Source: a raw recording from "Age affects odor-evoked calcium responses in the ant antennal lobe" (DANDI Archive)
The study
The authors image calcium in the antennal lobe of living clonal raider ants (Ooceraea biroi) about two weeks old (nurse-like) or two months old (forager-like), and ask whether odour coding differs with age. Ants receive five general odorants, two alarm pheromones or the paraffin oil solvent; odours are at 3% or 48%.

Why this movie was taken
It is one recording of many in that collection, not chosen for what it shows. A 15-day-old worker (clonal line B; ie1-DsRed, ObirOrco-QF2, 15xQUAS-GCaMP6s) gets 3% ethanol, a general odorant, triggered from 2.4 to 7.4 s. GCaMP6s reports calcium in Orco-positive olfactory sensory axons in the glomeruli. Right antennal lobe; up is lateral, right anterior, though the picture may be rotated or mirrored. Top row: mean of 4 planes 25-70 µm deep; bottom: 4 planes 85-130 µm. Left: fluorescence, contrast set per row. Right: dF/F against the first 3 volumes (dark grey no change, brighter a rise, black a fall). 40 two-photon volumes, 1.21 s apart, 0-47.18 s; 0.385 µm per pixel. Only 8 of 33 planes are used, so some glomeruli are missed. Aligned in x and y only: depth shifts can give flicker or mottling, and bleaching slow dimming.

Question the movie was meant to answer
Does calcium in the glomeruli change around the ethanol stimulus, and if so where, when and for how long?

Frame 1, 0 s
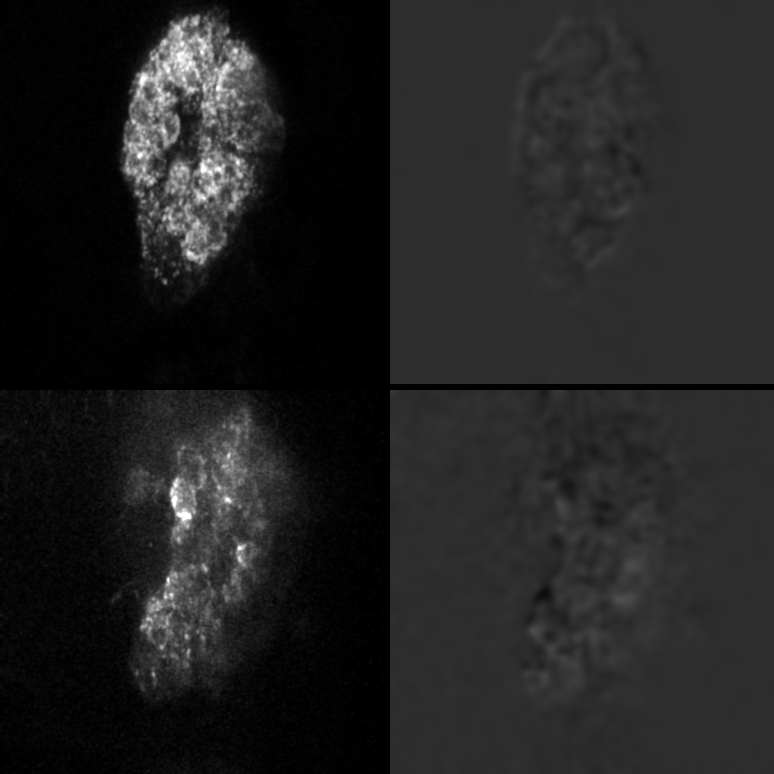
The antennal lobe is at rest, with its sensory axon terminals holding baseline calcium before ethanol arrives. These axons come from olfactory neurons in the antenna. In insects generally, neurons expressing the same odorant receptor converge on one glomerulus, where they synapse onto projection neurons and local interneurons; clonal raider ants have roughly 500 glomeruli. Each receptor works with Orco as an odour-gated cation channel, so a suitable odour makes the neuron fire, and spikes open calcium channels in its terminals. GCaMP6s in the Orco-positive axons reports that presynaptic calcium, not the output of the projection neurons.

In the shallower planes, axon terminals fill closely packed, rounded glomeruli around a dark core that probably holds neuropil or tracts without labelled axons. In the deeper planes labelling is sparser, and one compact glomerulus stands out. Its high resting fluorescence could reflect dense axons, strong expression or raised resting calcium, so it does not by itself mean activity.

The dF/F signal is close to zero; its faint mottling, including adjacent light and dark patches deep in the lobe, fits small shifts between volumes rather than glomerular responses. The test is whether 3% ethanol, triggered at 2.4 s, recruits a few glomeruli, many or none of those sampled.

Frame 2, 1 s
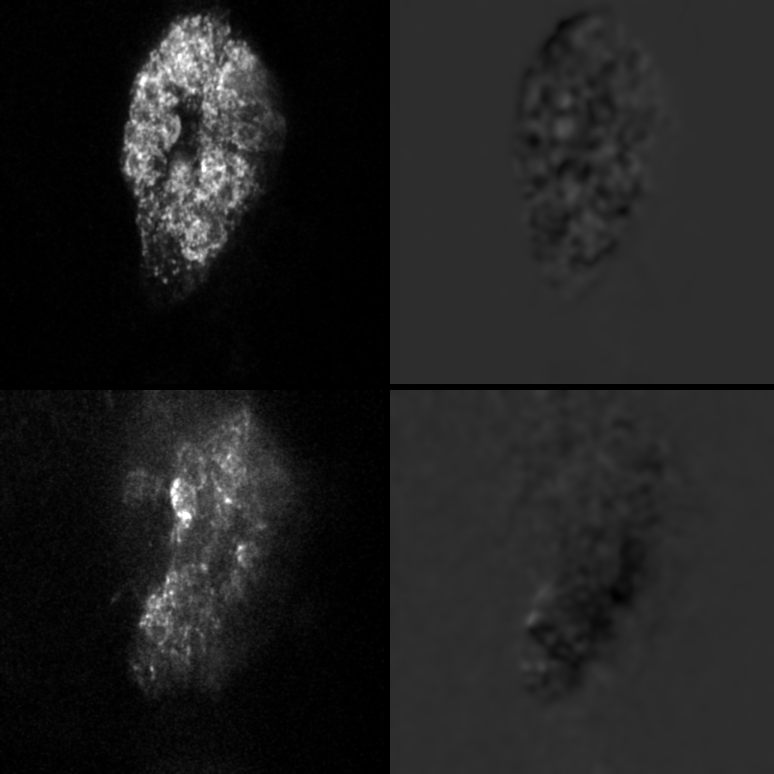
The axon terminals are still at rest: ethanol has not been triggered, and no glomerulus shows a clear calcium rise. In the deeper planes, fluorescence falls in a band along one flank and across the sparsely labelled end of the lobe, while a thin rim on the opposite edge brightens. This paired change crosses several glomeruli instead of filling one, and part of the flank that falls was slightly above baseline at 0 s, so the brain probably moved a little in depth. A real drop in resting calcium across many axons is possible but less likely, since receptor channels would have to close or firing stop in many neuron types together without any stimulus.

The shallow glomeruli show only finer mottling, and the compact deep glomerulus stays bright without a matching dF/F rise. Because this volume is part of the baseline, these swings set the noise level: an ethanol response should exceed them, fill a glomerulus and persist over several volumes.

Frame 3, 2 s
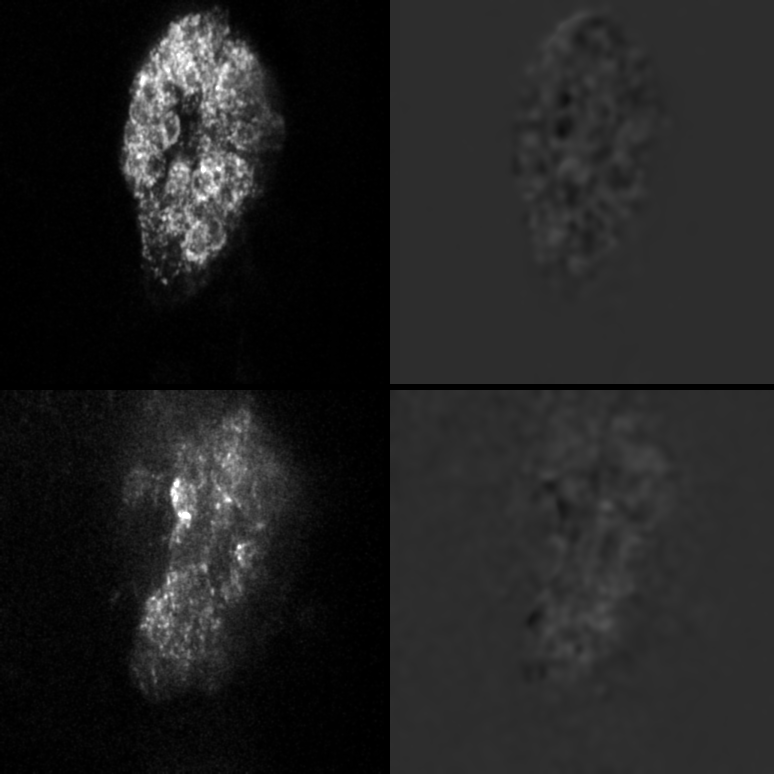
The sensory axons still show no ethanol response as the stimulus is triggered. This volume starts at about the trigger time, and the odour must still reach the antenna and drive spikes to the terminals.

In the deeper planes, the flank and sparsely labelled end that dimmed at 1 s are back at or slightly above baseline, while the opposite rim flips from brighter to darker. This reversal across many glomeruli supports brain movement, perhaps from muscle or haemolymph pulsation, over a real calcium swing. Because this is the last baseline volume, its slight rise also partly mirrors the earlier dip.

In the shallow planes, several glomeruli now appear as rings with brighter edges and dimmer centres, without matching dF/F rises, probably because the section cuts them at a different depth. In honeybees, sensory axons end mainly in the outer rind of each glomerulus; a similar arrangement here would produce such rings.

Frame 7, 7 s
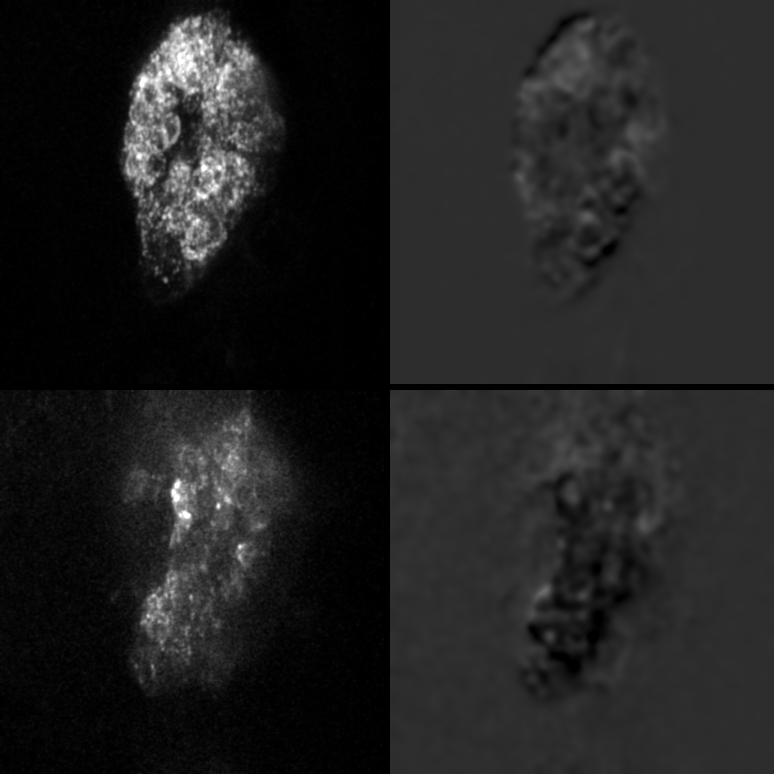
Ethanol should now be reaching the antenna, and a broad group of terminals at the probably lateral end of the shallow lobe brightens for the first time. Their signal steps up by about 10% at 6 s and holds at 7 s, 4 to 5 s after the trigger. Most of the patch rises together and its axon texture barely changes, as a weak presynaptic response across several receptor types would look. However, it outlines no glomerulus, and by 7 s a dark rim lies beside it, so movement is not excluded.

Other changes fit movement better. At 4 to 6 s one shallow glomerulus gains a bright cap while dark spots deepen beside the core, and both fade at 7 s; the lateral patch does not follow them. In the deeper planes, a band along one flank rises by about 15% at 5 s, becomes patchy at 6 s and is lost by 7 s; this flank also swung before the odour.

At 7 s, signal drops abruptly across the deep flank and sparsely labelled end. The fall cuts across glomeruli within one volume while opposite edges of the shallow lobe darken, so a tilt or depth shift explains it best; whether ethanol provoked that is unknown. Odour-evoked inhibition could also lower presynaptic calcium, but would not easily darken the edges.

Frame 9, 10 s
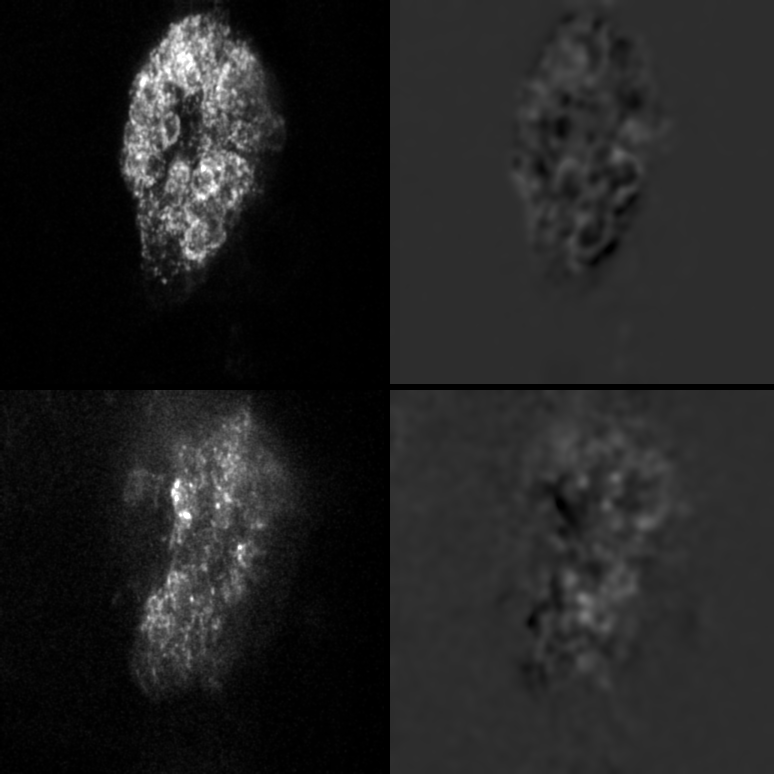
The odour trigger ended at 7.4 s, and no sampled glomerulus fills with signal during the stimulus or just after it. The broad patch of terminals at the lateral end of the shallow lobe is the one stimulus-timed rise that holds: it is still about 10% up at 8 s and 6% at 10 s. A weak, widespread calcium response that decays slowly would behave like this, but so could a partial shift of that end. The shallow bright cap and the dark spots beside the core return together, with dark rims at the lobe's edge, as expected from a changed section.

The deep fall persists at 8 s, then reverses within one volume: by 10 s the sparsely labelled end and the adjoining flank are patchily above baseline, while a dark sliver lies along the compact bright glomerulus. A delayed rise or a rebound after inhibition is possible. However, the patches do not fill identifiable glomeruli, fall and recovery sweep the same broad region together, and fine terminal texture sharpens as the signal returns, so the brain probably moved back towards its earlier depth.

A true late response should hold these deep patches up over the next volumes; movement should scatter or reverse them.

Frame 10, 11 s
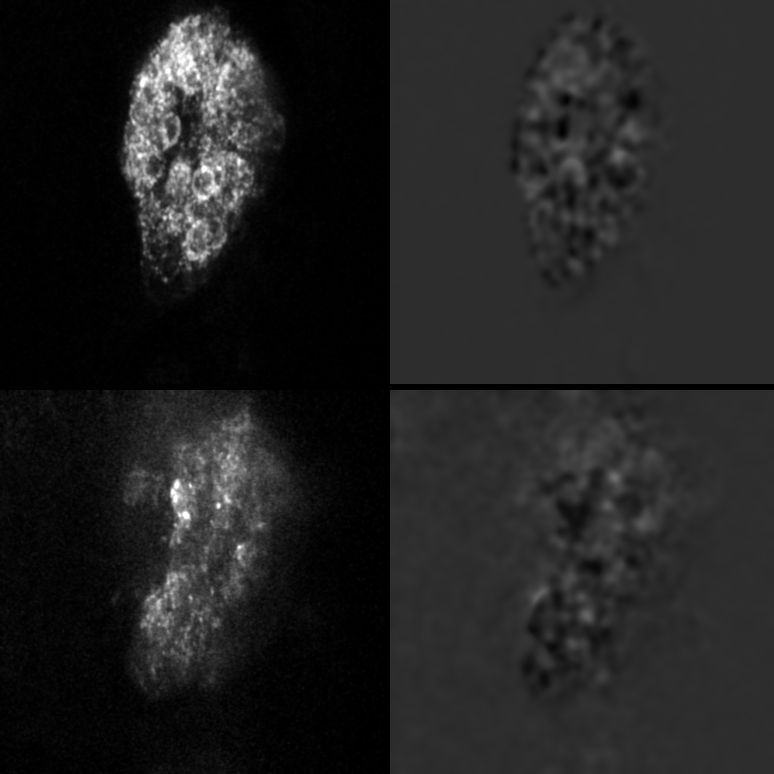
The axon terminals still show no clear glomerular response about 4 s after the trigger ended, and the possible late rise deep in the lobe is breaking up. Along the flank and towards the sparsely labelled end, the patches that were above baseline at 10 s shrink or mix with new dark spots. The dark sliver beside the compact bright glomerulus broadens into a wedge, and a thin bright rim appears against a dark one at the lobe's edge. GCaMP6s usually decays over a second or more, so a calcium rise could fade this fast, but fading alone would not create paired rims or new dark spots. Continued brain movement explains them better.

A few small deep spots persist in both volumes, so weak local activity in some terminals remains possible, though none fills a glomerulus. In the shallow planes, the lateral patch is still about 8% up, so it outlasts this deep reversal, which leaves a weak calcium rise open. The bright cap near the dark core strengthens while dark spots deepen around the core, and the dark edge along one side largely disappears as the opposite edge darkens; these paired changes again suggest displacement rather than activity or inhibition.

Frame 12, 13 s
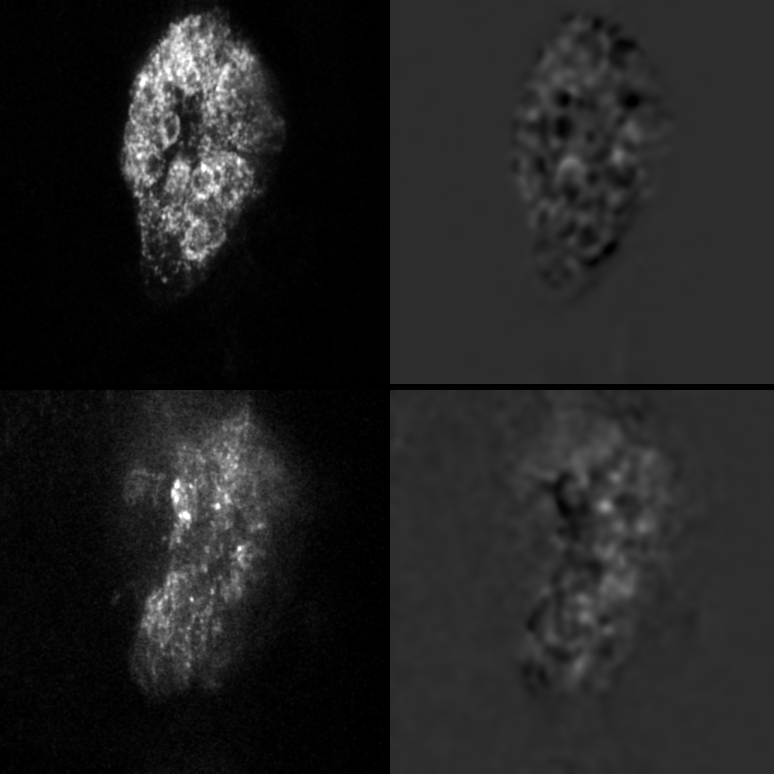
The sensory axons still show no clear ethanol response, but the deep flank away from the compact bright glomerulus is back above baseline. The rise spans the flank at 12 s and mostly holds at 13 s. Within it, one broader patch beside the small bright cluster midway along the flank appears at 12 s and fills in at 13 s. It could be activity in a local group of terminals, though its outline does not clearly match a glomerulus.

It starts about 5 s after the trigger ended, late for a direct receptor response; lingering odour, rebound or spontaneous firing could explain it. A return in depth remains likelier, because the same flank has risen and fallen repeatedly.

At 13 s a single punctum beside the compact glomerulus also jumps above its neighbours. It may be a varicosity with raised calcium, but it was missing at 0 to 1 s and already in view at 2 s, before odour could act, so it probably moved into the section. A dark crescent persists along the compact glomerulus, while in the shallow lobe the dark rim switches to the opposite side by 13 s, showing that the brain is still shifting. The shallow lateral patch remains about 6% up, its source still open.

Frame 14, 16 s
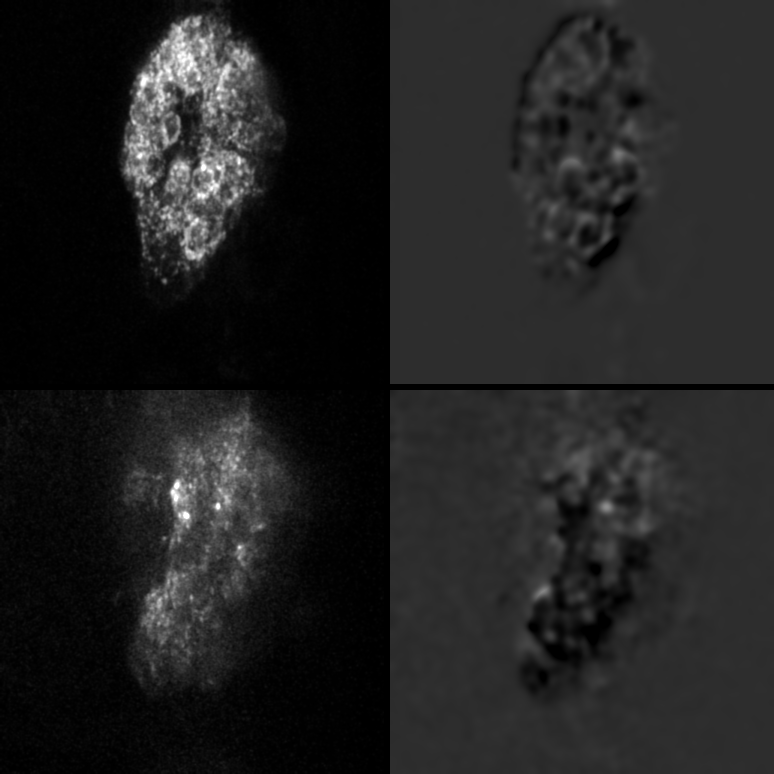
The deep sensory axons lose their candidate for late activity: the patch midway along the flank holds at 15 s, slightly weaker, then disappears by 16 s as signal drops across the sparsely labelled end and adjoining flank. The patch lasted about three volumes, but vanishes within a wider fall that crosses many terminals, leaves a bright rim on the opposite edge and blurs fine axon texture. Renewed brain movement therefore explains it better than calcium decay or inhibition.

This fall resembles the one at 7 to 8 s but comes almost 9 s after the trigger ended, so such falls do not need ethanol; recurrent body or brain movements would suffice. In the shallow lobe, dark rims move and glomerular rings sharpen without a filled glomerulus. The broad lateral patch sinks to about 3% above baseline. This slow decline could be decaying calcium; the same pattern of rims and deep loss does not bring the patch back to its strength at 7 to 8 s, so posture alone does not fully account for it.

One small bright point beside the compact glomerulus persists through the fall. It matches a bright punctum, probably an axon varicosity with raised calcium or one shifted into focus, not a glomerular response.

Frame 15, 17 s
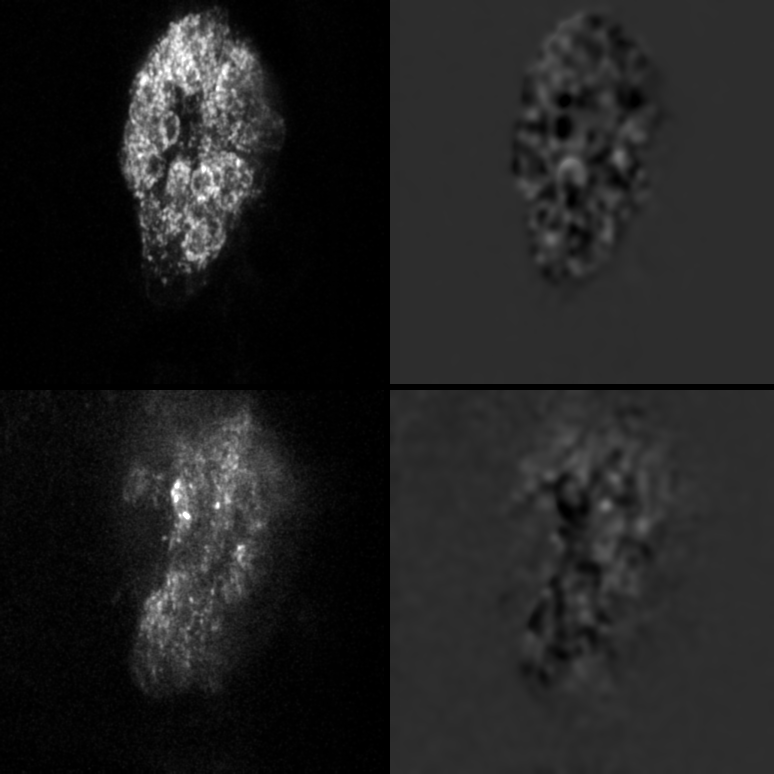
The sensory axons deep in the lobe regain most of their signal within one volume, so the fall at 16 s did not reflect a lasting loss of calcium. The sparsely labelled end returns to a fine mix of light and dark, its axon texture sharpens, and the bright rim on its edge disappears. Terminals released from inhibition could also recover quickly, but sharper texture together with loss of the rim points to the brain settling back towards its earlier depth. The flank is again slightly above baseline, but its former candidate patch does not return as a distinct spot, which weakens the case for local late activity.

The punctum beside the compact glomerulus remains raised but fainter. In the shallow lobe, the dark rims largely fade, while one glomerulus below the dark core keeps a bright cap in both volumes. Calcium could be raised in its outer terminals, but a changed section through its rind is likelier because dark spots lie close by.

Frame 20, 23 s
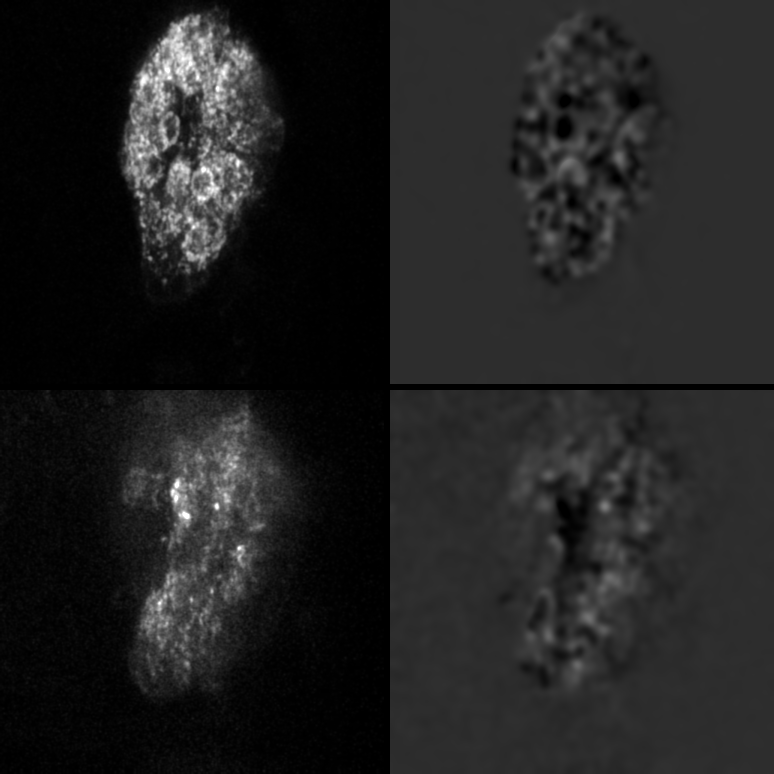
The sensory axons show no lasting calcium response 10 to 16 s after the trigger ended; signal deep in the lobe rises and falls repeatedly. The flank and the end farther from the compact glomerulus dim at 18 s, brighten at 19 to 21 s, dim at 22 s and partly recover by 23 s. The candidate patch midway along the flank reappears in the brighter volumes, so its loss at 17 s was not final. Repeated spontaneous bursts in local terminals could do this, but the patch rises and falls with many neighbouring axons, which favours brain movement.

In the shallow lobe, the broad lateral patch has returned to baseline by 23 s, completing a slow decline. The bright cap near the dark core and the dark spots beside the core hold for about 6 s, and the punctum beside the deep compact glomerulus stays raised. Sustained local calcium changes are possible, but the gains and losses stay closely paired. The deep wedge along the compact glomerulus also widens substantially over these volumes, so the lobe is probably drifting slowly away from its baseline position beneath the faster swings.

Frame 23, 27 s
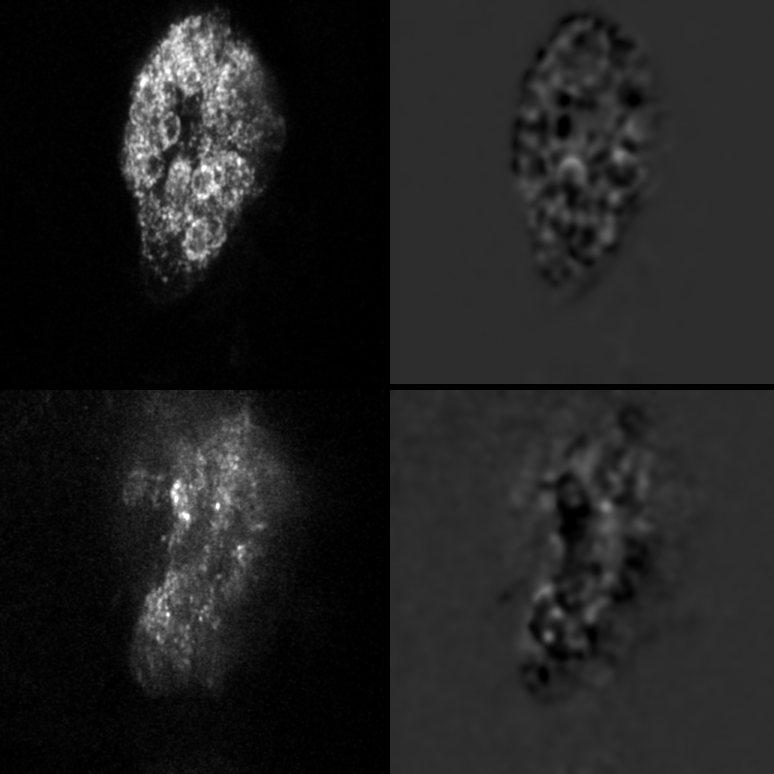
The sensory axons show no late ethanol response, now 16 to 20 s after the trigger ended. The deep flank stays mildly above baseline at 24 s, breaks into spots at 25 s, and by 27 s its midway part, where the candidate patch lay, has dropped below baseline. Decaying calcium should settle back towards baseline; going below it would need suppressed terminals. At the same time the sparsely labelled end splits into bright puncta ringed by dark, and its fine axon texture changes, so a new section through the axons explains both better than inhibition.

The punctum beside the compact glomerulus stays raised while its neighbours reverse, as it has since 13 s. GCaMP6s would need continued firing to hold it up, so steady activity in one varicosity is possible, but so is a lasting small shift that keeps it in focus. The wedge along the compact glomerulus and the shallow bright cap also persist, while a dark rim returns around the far end of the shallow lobe.

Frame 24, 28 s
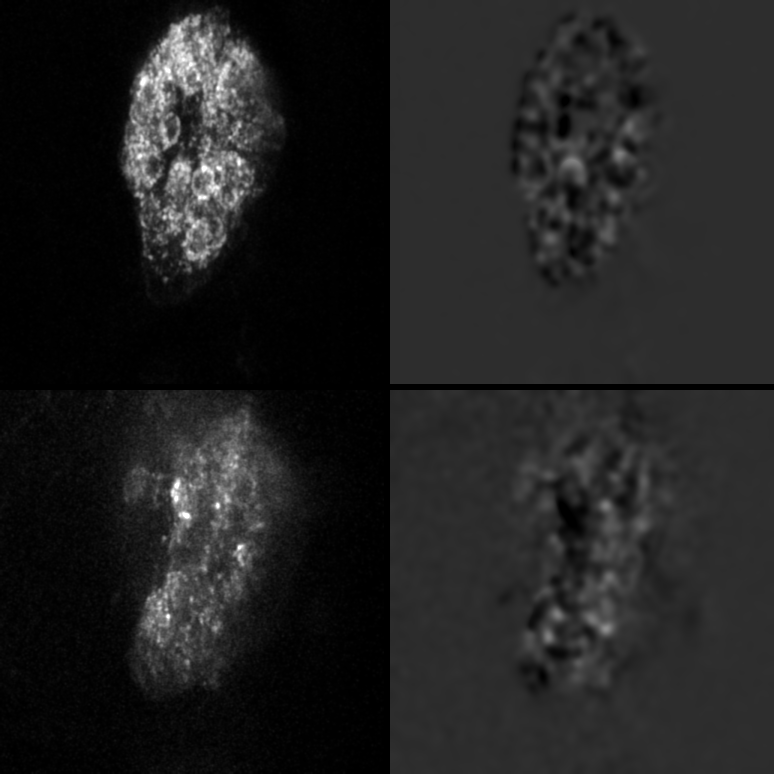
The deep sensory axons regain signal within one volume, about 21 s after the trigger ended, still without an ethanol-locked response. The flank's midway part, below baseline at 27 s, returns to or slightly above it, and a brighter patch forms where the flank meets the sparsely labelled end. Terminals there could have fired briefly, and GCaMP6s can rise this fast. However, the recovery spans many axons, and at the same time the dark wedge along the compact glomerulus shrinks somewhat and the fine axon texture changes, so the brain probably shifted back in depth.

The puncta in the sparsely labelled end stay raised as the dark ring around them breaks up, and the punctum beside the compact glomerulus also persists. In the shallow lobe, the bright cap and the dark spots beside the core hold almost unchanged, while the dark rim at the far end becomes patchier. Movement therefore seems to disturb the deep planes more than the shallow ones.

